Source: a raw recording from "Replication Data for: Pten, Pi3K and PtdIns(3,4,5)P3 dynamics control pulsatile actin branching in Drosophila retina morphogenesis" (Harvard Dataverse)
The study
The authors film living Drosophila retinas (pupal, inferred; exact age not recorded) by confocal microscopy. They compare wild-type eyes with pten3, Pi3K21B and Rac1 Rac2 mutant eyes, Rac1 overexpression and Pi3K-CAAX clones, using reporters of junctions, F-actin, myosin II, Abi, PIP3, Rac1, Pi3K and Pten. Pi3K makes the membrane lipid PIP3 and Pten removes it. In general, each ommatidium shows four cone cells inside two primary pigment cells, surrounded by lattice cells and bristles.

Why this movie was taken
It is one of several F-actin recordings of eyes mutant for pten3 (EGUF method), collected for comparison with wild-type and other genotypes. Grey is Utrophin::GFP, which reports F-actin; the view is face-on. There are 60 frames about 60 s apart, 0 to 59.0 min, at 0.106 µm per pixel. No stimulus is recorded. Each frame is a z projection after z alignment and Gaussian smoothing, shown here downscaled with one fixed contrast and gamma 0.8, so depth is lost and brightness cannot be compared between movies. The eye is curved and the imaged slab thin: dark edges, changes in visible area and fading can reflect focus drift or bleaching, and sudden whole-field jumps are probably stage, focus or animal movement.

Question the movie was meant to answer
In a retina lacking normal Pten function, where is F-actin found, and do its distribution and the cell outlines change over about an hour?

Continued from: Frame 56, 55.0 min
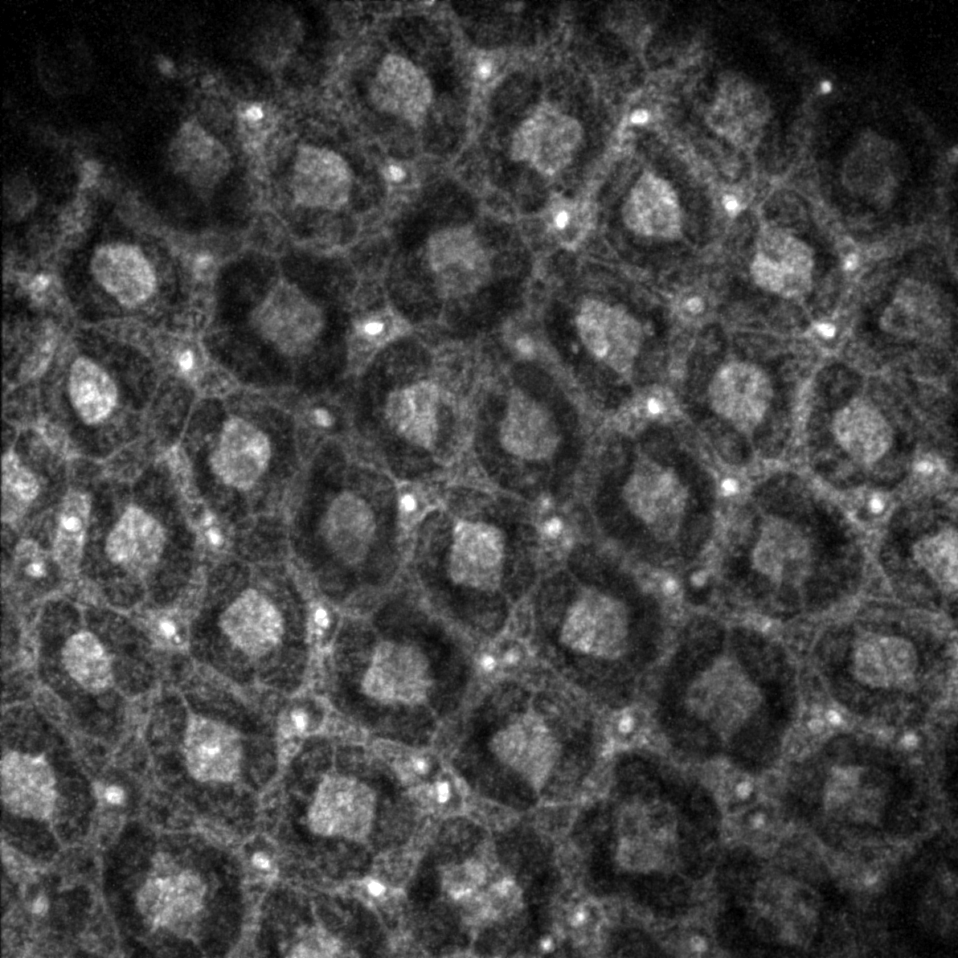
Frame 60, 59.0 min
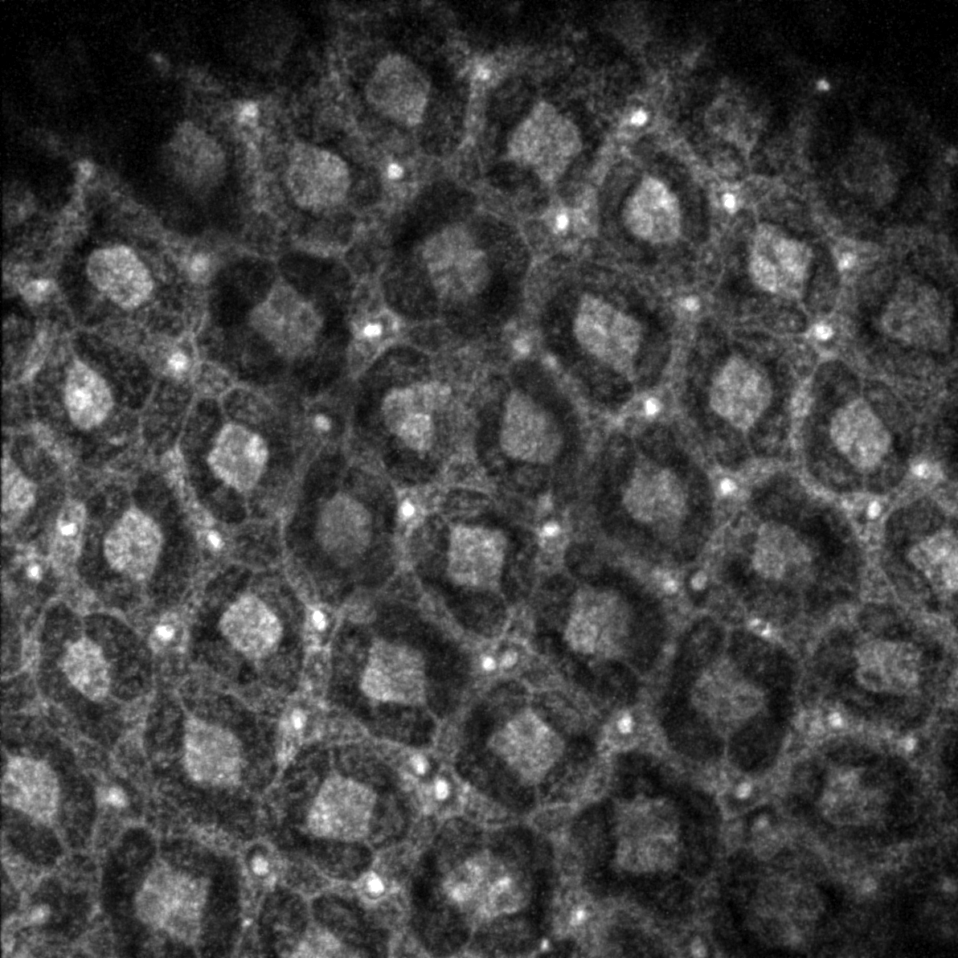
The cone cells end the hour still reshaping, and the dense actin focus I described at 55 minutes proves short-lived: it no longer stands out at 56, so it lasted about five minutes. Loss of the slab is possible, but the cap around it stays bright, favouring local disassembly. The left-hand group's compact spot has stood out again since 56 minutes.

That group draws out a point by 58–59 minutes, while its neighbour down and to the right passes from a rounded to a kite shape, then squares off. The mid-eye group regains its corners, and one toward the top becomes star-like. Probably cone–primary borders keep shifting between pull and relaxation.

Over the hour, F-actin stays dense in cone cells, sparse in primary pigment cells and concentrated in bristles, with shapes fluctuating but no clear neighbour exchange. One change is gradual: nearly all clearly outlined caps have widened, from about 31 to 35–36 µm², while the distance between neighbouring groups grew only about 1–2%. The cone cells' actin-rich surface has therefore probably gained area within its ommatidium, unless slow depth drift produces the trend. Whether reduced Pten causes it cannot be told from this movie.

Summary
The pupal eye is a patterned epithelium in which each cone-cell group shares an actin-rich apical surface, bordered by actin-poor primary pigment cells. Lattice cells carry an intermediate meshwork, and compact bright spots fit bristle cells. This layout held from 0 to 59 min, with no clear neighbour exchange, while the boundary of each cone group kept changing. The mid-eye group, square at the start, was rounder at 8 min, sharp-cornered at 16, 31, 47 and 59, and blunter at 23, 38–39 and 55. These are snapshots of quick fluctuation rather than a slow cycle: outlines changed by about 6% of cap radius in one minute and 8% in eight, part of it image grain. Changes in cap area were uncorrelated between neighbours, so actomyosin tension and actin-driven pushing are probably balanced locally. Beneath this, caps widened slowly, from about 31 to 35–36 µm², with group spacing nearly constant; depth drift could contribute. Actin within the caps also turned over: a lower-right cap became a cross, filled in by about 31 min and was uneven again by 55, and one focus lasted from about 51 to 55 min. Primary pigment cells lost and regained patches of mesh, although tilt could contribute. Progressive darkening along the upper edge probably reflects curvature and focus drift rather than actin loss.

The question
The movie answers the descriptive question partly. F-actin is dense in cone cells, intermediate in lattice cells, sparse over primary pigment cells and concentrated in bristle spots, as the 0, 31 and 59 min frames clearly show. Its distribution among cell types stays stable, while its fine texture and the cone-group outlines change and the caps widen by about 13%. Small outline changes are less certain because depth is lost in projection. The movie cannot show whether reduced Pten causes these behaviours: PIP3, Rac and myosin are not labelled. In one wild-type movie of the same set, analysed with the same coarse method, outlines fluctuate with similar size and persistence, so fluctuation alone is not a sign of Pten loss. Wild-type caps there do not widen and are more cleft, with a tidier lattice, but the ages are unrecorded.

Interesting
1. Cone groups fluctuate in shape out of step with their neighbours. Primary pigment cells may drive this, since their pulsing actomyosin shapes cone cells in other work (PMC12848579). I am fairly confident of the fluctuation, but not of its cause or of any period. Segmenting outlines alongside labelled junctions and myosin, every few seconds, would test whether myosin rises before borders shorten.

2. Some caps form compact actin foci. The left-hand group's spot is clear at 16 min, blended in at 31 and distinct again by 39 and from 56 min. These could be contractile nodes or sites of branched assembly at cone–cone contacts. Confidence is moderate; thin z-stacks with Abi or myosin reporters would separate assembly from depth shifts.

3. Several bristle-like spots sit in pairs less than 4 µm apart, including one pair toward the lower middle that lasts from 0 to 59 min. Pairs also occur in a second pten3 eye and are rare in two wild-type eyes. They could be extra or displaced bristles, or two structures of one bristle. I am confident of the pairing but not its identity or cause. Bristle-lineage markers, with counts in age-matched eyes, would decide.

